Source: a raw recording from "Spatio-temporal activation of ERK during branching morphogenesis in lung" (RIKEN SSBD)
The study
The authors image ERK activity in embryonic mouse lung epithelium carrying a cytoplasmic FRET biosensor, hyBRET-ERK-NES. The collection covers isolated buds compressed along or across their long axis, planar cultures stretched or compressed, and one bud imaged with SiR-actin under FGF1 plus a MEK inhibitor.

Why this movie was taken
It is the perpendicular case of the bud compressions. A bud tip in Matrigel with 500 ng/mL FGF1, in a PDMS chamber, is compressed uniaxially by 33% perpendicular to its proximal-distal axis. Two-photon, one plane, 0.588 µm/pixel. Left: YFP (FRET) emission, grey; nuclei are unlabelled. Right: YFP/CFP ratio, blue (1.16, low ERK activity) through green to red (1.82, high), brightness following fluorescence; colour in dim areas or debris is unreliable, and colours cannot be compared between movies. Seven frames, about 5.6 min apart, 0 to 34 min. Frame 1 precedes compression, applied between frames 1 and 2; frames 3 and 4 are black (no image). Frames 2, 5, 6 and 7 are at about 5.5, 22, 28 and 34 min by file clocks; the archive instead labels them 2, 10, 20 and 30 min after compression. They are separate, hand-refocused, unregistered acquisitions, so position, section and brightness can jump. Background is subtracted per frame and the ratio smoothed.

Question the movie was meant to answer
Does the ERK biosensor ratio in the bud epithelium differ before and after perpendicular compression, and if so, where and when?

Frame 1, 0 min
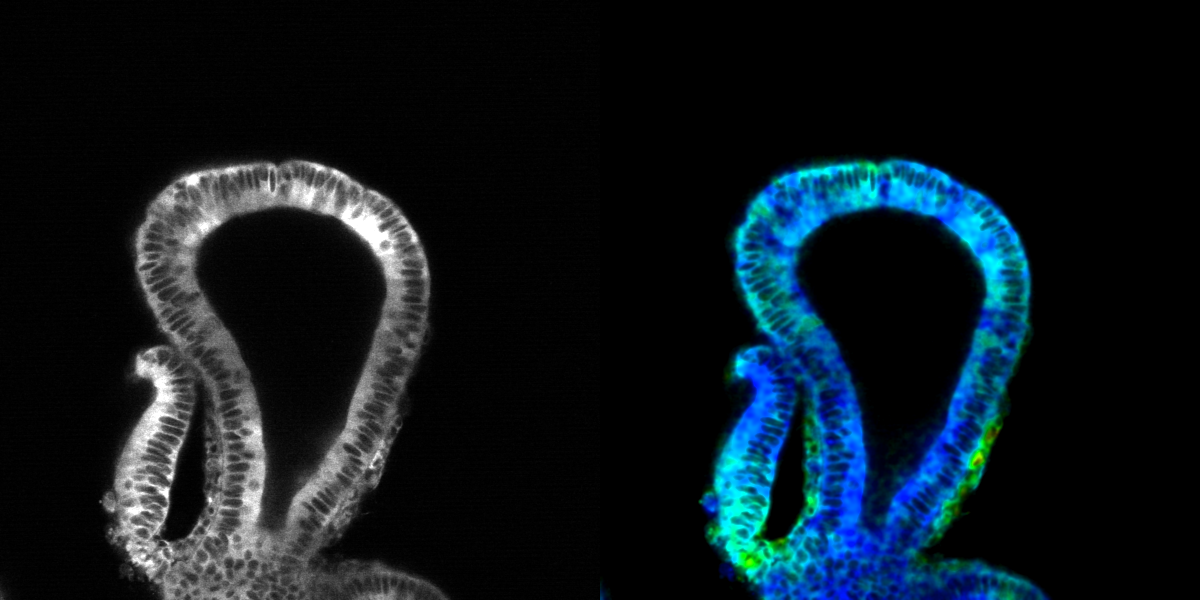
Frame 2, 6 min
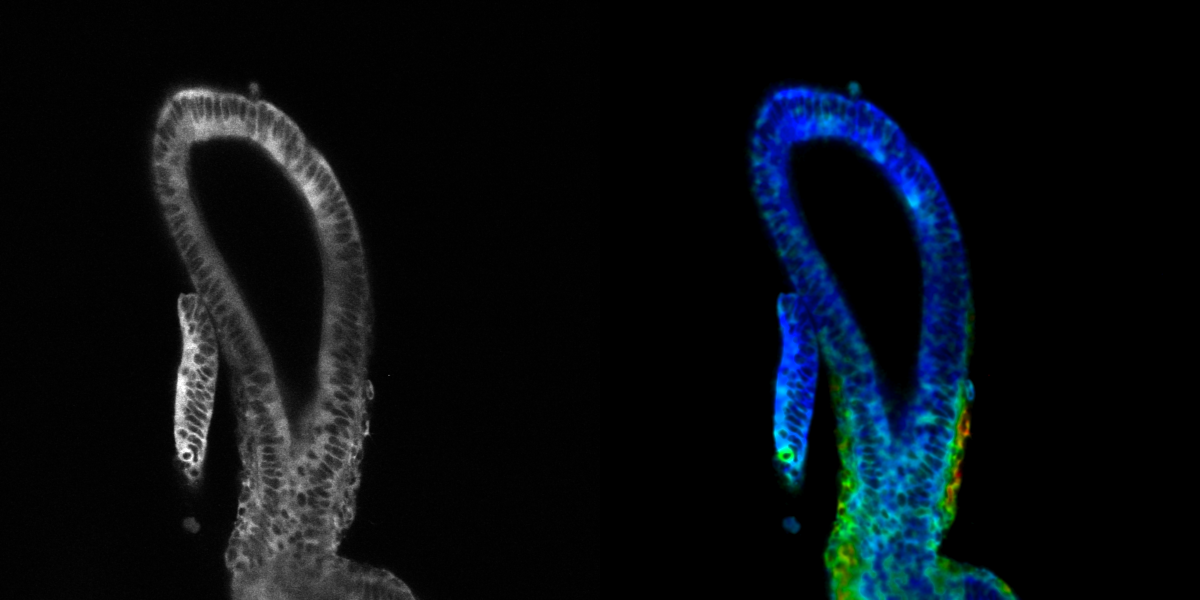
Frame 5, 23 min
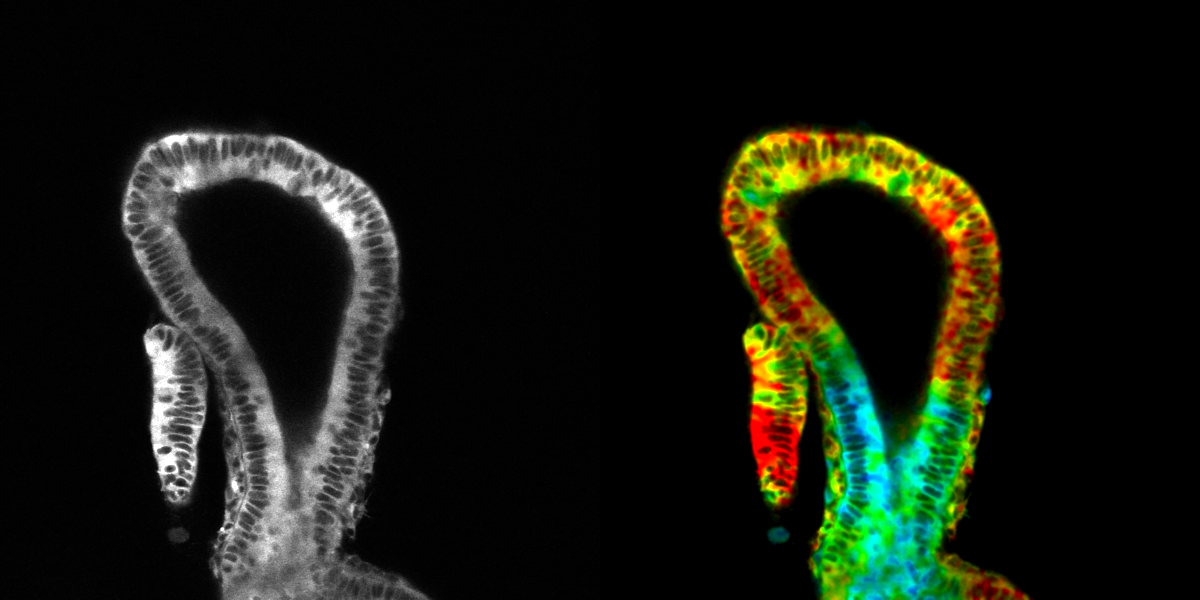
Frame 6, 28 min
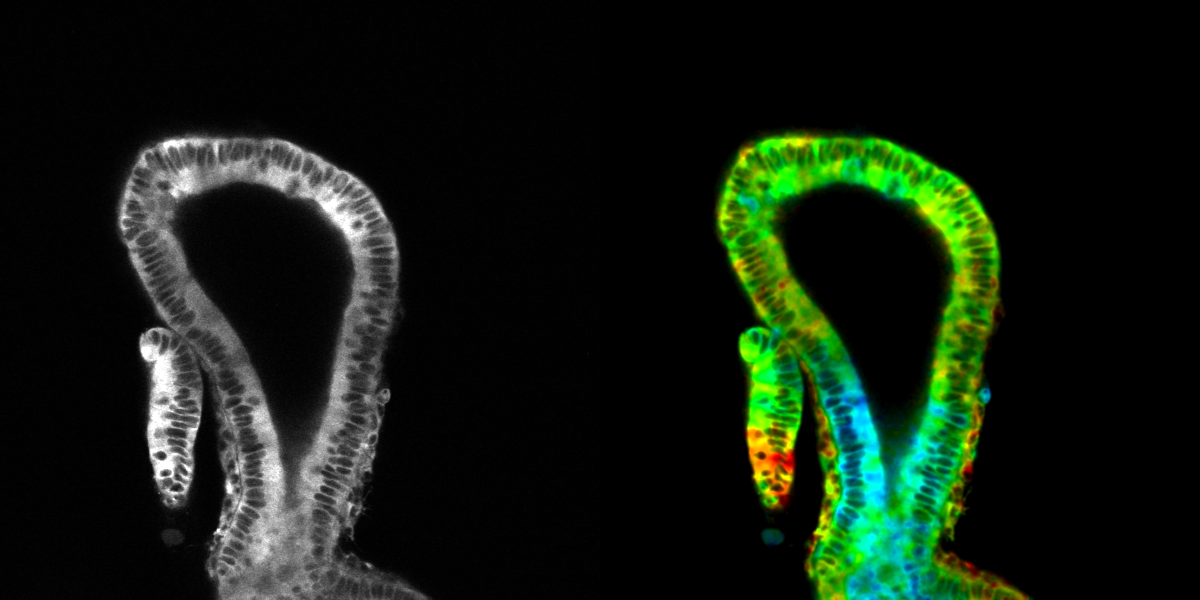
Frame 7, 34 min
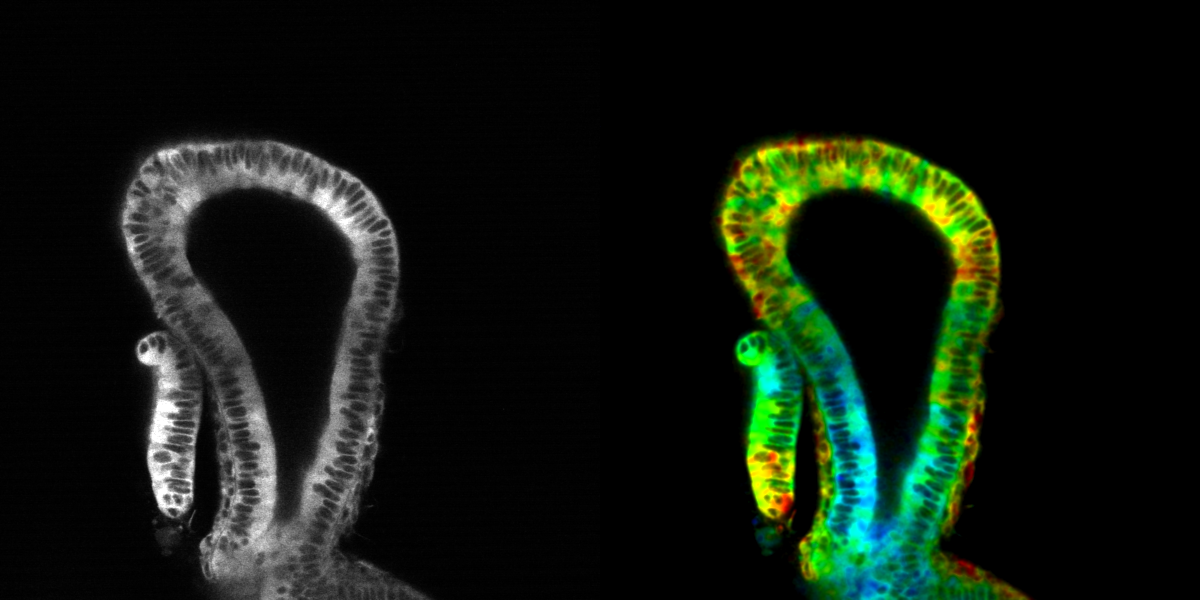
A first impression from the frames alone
Flap ERK stays highest at the newly free end and shrinks back toward it: possible wound response rather than shared handling. Seen: the flap base is joined to the explant at 0 min and is free in every later image. At 6 min the flap is uniformly low except for one ring-like cell at this lower end. At 23 min most of the lower flap is at the top of the scale; at 28 min only roughly the lower third is high, and at 34 min only the lowest cells, while the upper end stays intermediate. Known: wounded epithelia often activate ERK from the damaged edge, through released or shed growth factors or lost tension. Inference: if the flap tore during compression, its ERK may be a local damage response spreading from and retreating to the tear. The flap would then be a poor control for handling or FGF recovery, which weakens the notes' argument that the bud rise is shared. Against it: the upper end is also cut but not high, and the detachment could be a change of section.

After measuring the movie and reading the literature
Torn lung flap's ERK gradient predates compression
A loose strip of embryonic lung tissue has a higher ERK sensor ratio toward its lower end in all five images, including the one before the sample was squeezed, so a tear made by squeezing cannot have started the gradient, although it might have strengthened it.

The deciding tests, a z-stack of the flap base and a flap left uncompressed through the same time course, cannot be run on this dataset, and the only other movie has no such flap. Everything below is one flap in five images.

The flap is a strip of columnar epithelium beside the bud. Before compression its lower end is joined to the explant base and carries granular debris; in all four later images it ends freely. I converted the colour scale back to ratio and measured interior pixels along the flap.

The lower part is higher than the upper part in five of five images, including the one before compression, where the ratio falls from 1.43 at the joined end to about 1.22 higher up. The gradient survives dropping the lowest 22 µm and aligning from the upper end. The first reader named the same gradient in an uncompressed, undamaged flap as a refutation; the 0 min image largely supplies it, although debris means that end cannot be called undamaged.

The high zone is also not centred on the free end: the very end is the maximum only at 34 min, and at 23 min it is at 1.68 against 1.81 further in. The apparent shrinkage is mainly a fixed colour threshold crossing a flap that is falling overall. One boundary fit moves from 55 to 47 to 43 µm, but a second method gives no consistent retreat at 34 min.

Against a purely carried-over gradient, its contrast grows from about 0.07 to 0.23 after 6 min. An added local response, or slower decay in the lower end, remains possible. The stump, which would be the other side of a tear, is no higher than the nearby outer rim.

The upper flap follows the distal bud within about 0.05 in four of five images, so the flap keeps value as a comparison for shared handling or FGF recovery. Part of that shared rise may be technical: lower bud bands rise by about 0.17 and a debris spot by about 0.09 between 6 and 23 min, against 0.45 in the upper flap. Per-frame background subtraction, smoothing, clipping, hand refocus and the missing images at 11 and 17 min could all distort levels and timing; they do not readily create the same gradient direction five times. A change of section could have produced the apparent detachment.

Wound-edge ERK is well known in Xenopus embryos (PMC3820245) and mouse skin (PMC4337632). What is seen is a gradient; its cause is untested, and the source paper could not be read.

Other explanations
1. Compression tore the flap and added a wound response (about 0.2). For: joined then free; stump; contrast grows. Against: the gradient precedes it; the end is low at 6 min; the very end is not the maximum in 2 of 3 late images; the stump side shows no specific rise (junction box 1.53, 1.57, 1.55 against outer rim 1.53, 1.62, 1.62 at 23, 28 and 34 min); the other free end is not high.
2. Older dissection damage at the debris-bearing end (about 0.25, overlaps the best explanation). For: debris and blebs at 0 min. Against: the upper free end is low.
3. Section or focus change (about 0.1 for the gradient, about 0.4 for the apparent detachment). For: hand refocus, changing lumen depth. Against: still free at 34 min in a section of similar depth; the gradient is in every section.
4. Ratio artefact (about 0.1): per-frame background, smoothing and clipping can shift levels by roughly 0.1-0.17 (debris, lower bud bands). Against: interior pixels of the brightest tissue carry the gradient, and brightness correlation is weak, 0.12-0.30.

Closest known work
Nearest: PMC3820245 (passages opened): Xenopus embryo wounds; pERK detectable from 2 min, high up to 30 min, reduced by 1 h, accumulating in wound-edge cells. Same: embryonic tissue and time scale. Differs: immediate and at the edge; here the end is low at 6 min and the maximum is inside the flap at 23 min.
PMC4337632 (passages opened; a second look in a check matched nothing): ERK FRET in mouse skin; activation propagates from wound edges at 1.4 µm/min and stays high. Same: wound-edge ERK, FRET sensor. Differs: known wound, outward wave.
PMC11364422 (passages opened): ERK FRET in mesenchyme-free embryonic mouse lung epithelium; ERK follows curvature. Same tissue, related sensor; the passages read show no flap or wound.
Left as new: only a gradient in one lung flap that widens after 6 min, of unknown cause.

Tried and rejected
Brightness-driven ratio: weak correlation. Edge pixels: gradient survives deeper erosion. Missing lower tissue: gradient survives alignment from the upper end. Retreat of the boundary: depends on method. Flat stalk as proof against an optical offset: withdrawn after lower bud bands were found to rise. Elevated stump as the other side of a wound: no higher than the outer rim. Debris spot as an inert reference: too dim and drifting. Fig3B as replicate: no comparable flap. The profile method does detect the sharp boundary visible by eye at 23 min. A check failed on an index error and was rerun as a check.

